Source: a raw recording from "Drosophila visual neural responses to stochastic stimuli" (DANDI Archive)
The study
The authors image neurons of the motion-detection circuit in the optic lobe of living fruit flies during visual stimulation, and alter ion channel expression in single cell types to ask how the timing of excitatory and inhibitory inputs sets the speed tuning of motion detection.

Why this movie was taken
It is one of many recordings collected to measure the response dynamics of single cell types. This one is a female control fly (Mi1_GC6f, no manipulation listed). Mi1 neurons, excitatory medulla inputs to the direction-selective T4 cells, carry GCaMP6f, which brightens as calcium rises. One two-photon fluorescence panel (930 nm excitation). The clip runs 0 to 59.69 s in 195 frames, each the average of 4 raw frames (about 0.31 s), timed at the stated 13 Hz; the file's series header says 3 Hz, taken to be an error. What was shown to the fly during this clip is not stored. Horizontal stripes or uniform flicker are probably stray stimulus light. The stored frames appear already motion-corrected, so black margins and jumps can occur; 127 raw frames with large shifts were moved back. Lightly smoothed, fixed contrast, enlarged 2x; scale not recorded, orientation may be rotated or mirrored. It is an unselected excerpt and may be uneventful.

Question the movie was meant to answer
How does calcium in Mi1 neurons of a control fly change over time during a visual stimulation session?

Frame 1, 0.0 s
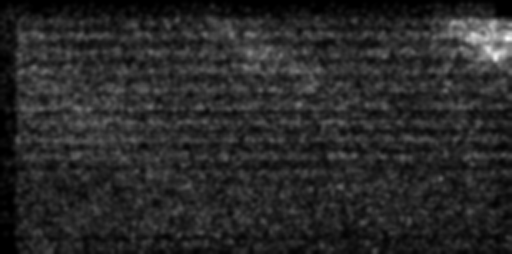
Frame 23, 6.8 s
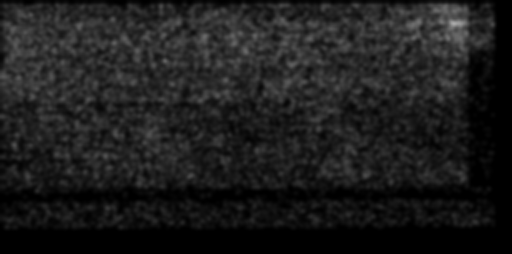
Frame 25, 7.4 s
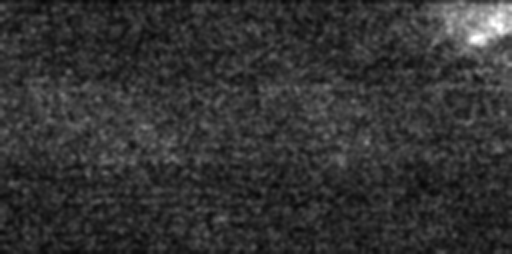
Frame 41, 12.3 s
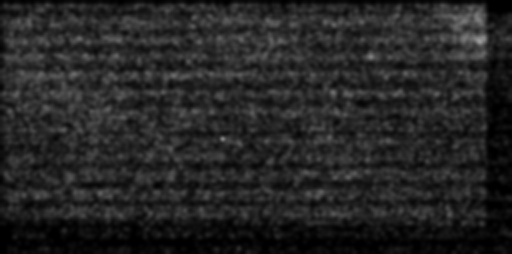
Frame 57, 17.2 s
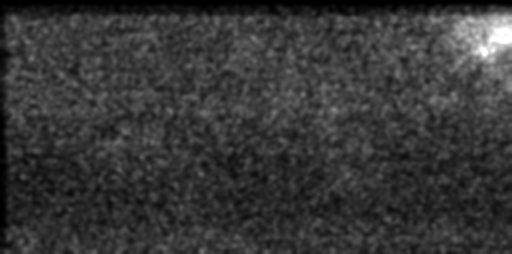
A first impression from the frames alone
Mi1 calcium signal follows a ten-second cycle, high under shifting bands and about half as high under fine stripes. In each readable cycle the GCaMP6f ridge is bright at stripe onset (near 9, 19, 29, 39, 49 and 59 s), falls, stays low until the stripes end and recovers under the bands. The falls near 29, 39 and 49 s occur with the field essentially complete and the ridge in place, so clipping does not explain them. Inference: Mi1 is driven by one stimulus phase and released by the other. A depth shift locked to the stimulus is still possible.

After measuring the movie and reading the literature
One fly's Mi1 patch dims and brightens cyclically
In one recording of one fly, a patch of fluorescent tissue labelled for Mi1 visual neurons dimmed to roughly half in each of five comparable ten-second light cycles, probably an ordinary calcium response to the light, but none of three other control recordings, one of them from this same fly, repeated it.

Mi1 neurons carry light-increment signals to the motion-sensing T4 cells. In one recording of a control fly, a bright patch of Mi1-labelled tissue at the image edge brightens and dims with a ten-second alternation in stray light: about five seconds of fine stripes, then five of broad bands. The limits come first. None of three other control recordings repeats it, one being from this same fly. The stimulus is not stored, and no structural marker, depth record or behaviour exists, so the cause is untested.

What is seen is solid. The patch was brighter late in the bands than late in the stripes in six of six cycles, and fell within the stripes in five of five testable cycles, from about 550 to 300. The counts hold in frames with almost no displacement, though these are few under the bands. The ten-second rhythm exceeds a correlated-noise null (p=0.001). "Half as high" describes the end of the stripe phase; its average is about 75%.

The dimming looks like a brightness change. The pattern within stripes is preserved and scales uniformly. Injecting a one-pixel shift disturbs the pattern more than the observed change does, and blurring cannot remove enough light. Against this, the bands pattern differs slightly from late stripes, small shifts correlate with brightness in some cycles, 42 of 98 band frames had to be dropped, and the brain moves mainly during bands. Movement in depth or arousal could still contribute. Fainter areas vary alike, but control regions also rise slightly, so that support is weak.

Processing could have mimicked part of it. Averaging four raw frames blends displaced images, mostly in bands, but this should dim the patch there, opposite to what is seen. The excerpt covers 780 of 10105 raw frames, so persistence across the session is unknown.

Other genotypes disagree. One slowpoke-overexpressing fly has the same sign in half its measured regions; one acetylcholine-receptor knockdown fly has the reverse in 10 of 12. No claim about Mi1 in general follows.

I favour an ordinary light response (about 65%), with stripes perhaps marking steady gray and bands flicker; that identification is inference. The nearest paper opened, PMC13211874, shows Mi1 GCaMP6f rising, holding and returning to baseline over five-second light steps. What remains new is only a mean-level difference in one patch. The source paper could not be read. I score this as real, local and ordinary.

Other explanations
1. Stimulus-locked depth shift, about 20%. For: applied movement is 134-753 px per band phase in the five complete cycles against 0-48 px in the stripe phases from 19 s on (180 px in the 9 s block); small shifts correlate with brightness in some cycles. Against: preserved pattern, uniform scaling, whole-corner light falling equally, position-matched result. Not excluded: columnar tissue could move in depth and look alike.

2. Arousal or movement-linked modulation, about 12%. For: movement and brightness share a phase; the rise takes about 2-3 s. Against: movement does not predict brightness within bands (r -0.20) or across cycles (134 px with mean 442; 753 px with 406). No behaviour stored.

3. Stray light, clipping, averaging or gain, about 3%. For: control regions shift slightly. Against: those shifts are 1-4 units against about 250; raw background is lower in bands (125 vs 139); two recordings under the same alternation are flat. Averaging 4 raw frames mixes displaced images mainly in bands, which should dim the patch there, the wrong direction. Bleaching cannot recover every cycle.

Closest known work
Nearest opened: PMC13211874 (passages). Mi1 with GCaMP6f under two-photon, 5 s ON and 5 s OFF full-field flashes: a transient rise, a sustained plateau, then a return to baseline at light-off; noise gave fast-ON receptive fields. Same: cell type, indicator, seconds-long light-driven calcium, 10 s epoch. Differs: defined flashes, not an unrecorded stripe/band alternation; the passages read do not report mean level under flicker versus steady light. That comparison is all that is left as new, and here it rests on one recording.
PMC8371135 (opened at passages): T4 inputs including Mi1 in a scheme; data on Tm9 and octopamine agonist effects, not Mi1 mean level.
PMC11450186 (opened, Mi1 searched): luminance gain control in Tm neurons; the one passage returned was genotype text.
PMC6079023 (not opened, abstract): hyperpolarising Mi1 by optogenetic stimulation of L1 lowers its calcium.
PMC9651947 (not opened, abstract): locomotion-linked gain in visual projection neurons; a lead for rival 2, different cells.

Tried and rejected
Clipping and sideways movement as full explanations: rejected by position matching. Row-light contamination: row subtraction leaves small residues only. Simple blur: rejected by the injected-blur control and corner-light total. Phase-randomised test: p=0.16, little power; replaced by AR(1) surrogates, p=0.001. My first mask for the other movies discarded too many frames (none left in rec_15983235); replaced by per-ROI analysis. The earlier wording "two of four other flies show no such cycle" left out the fly that reverses it and is withdrawn. Stimulus not recoverable from 4-frame averages. The literature search is limited: ten searches used, an eleventh refused.

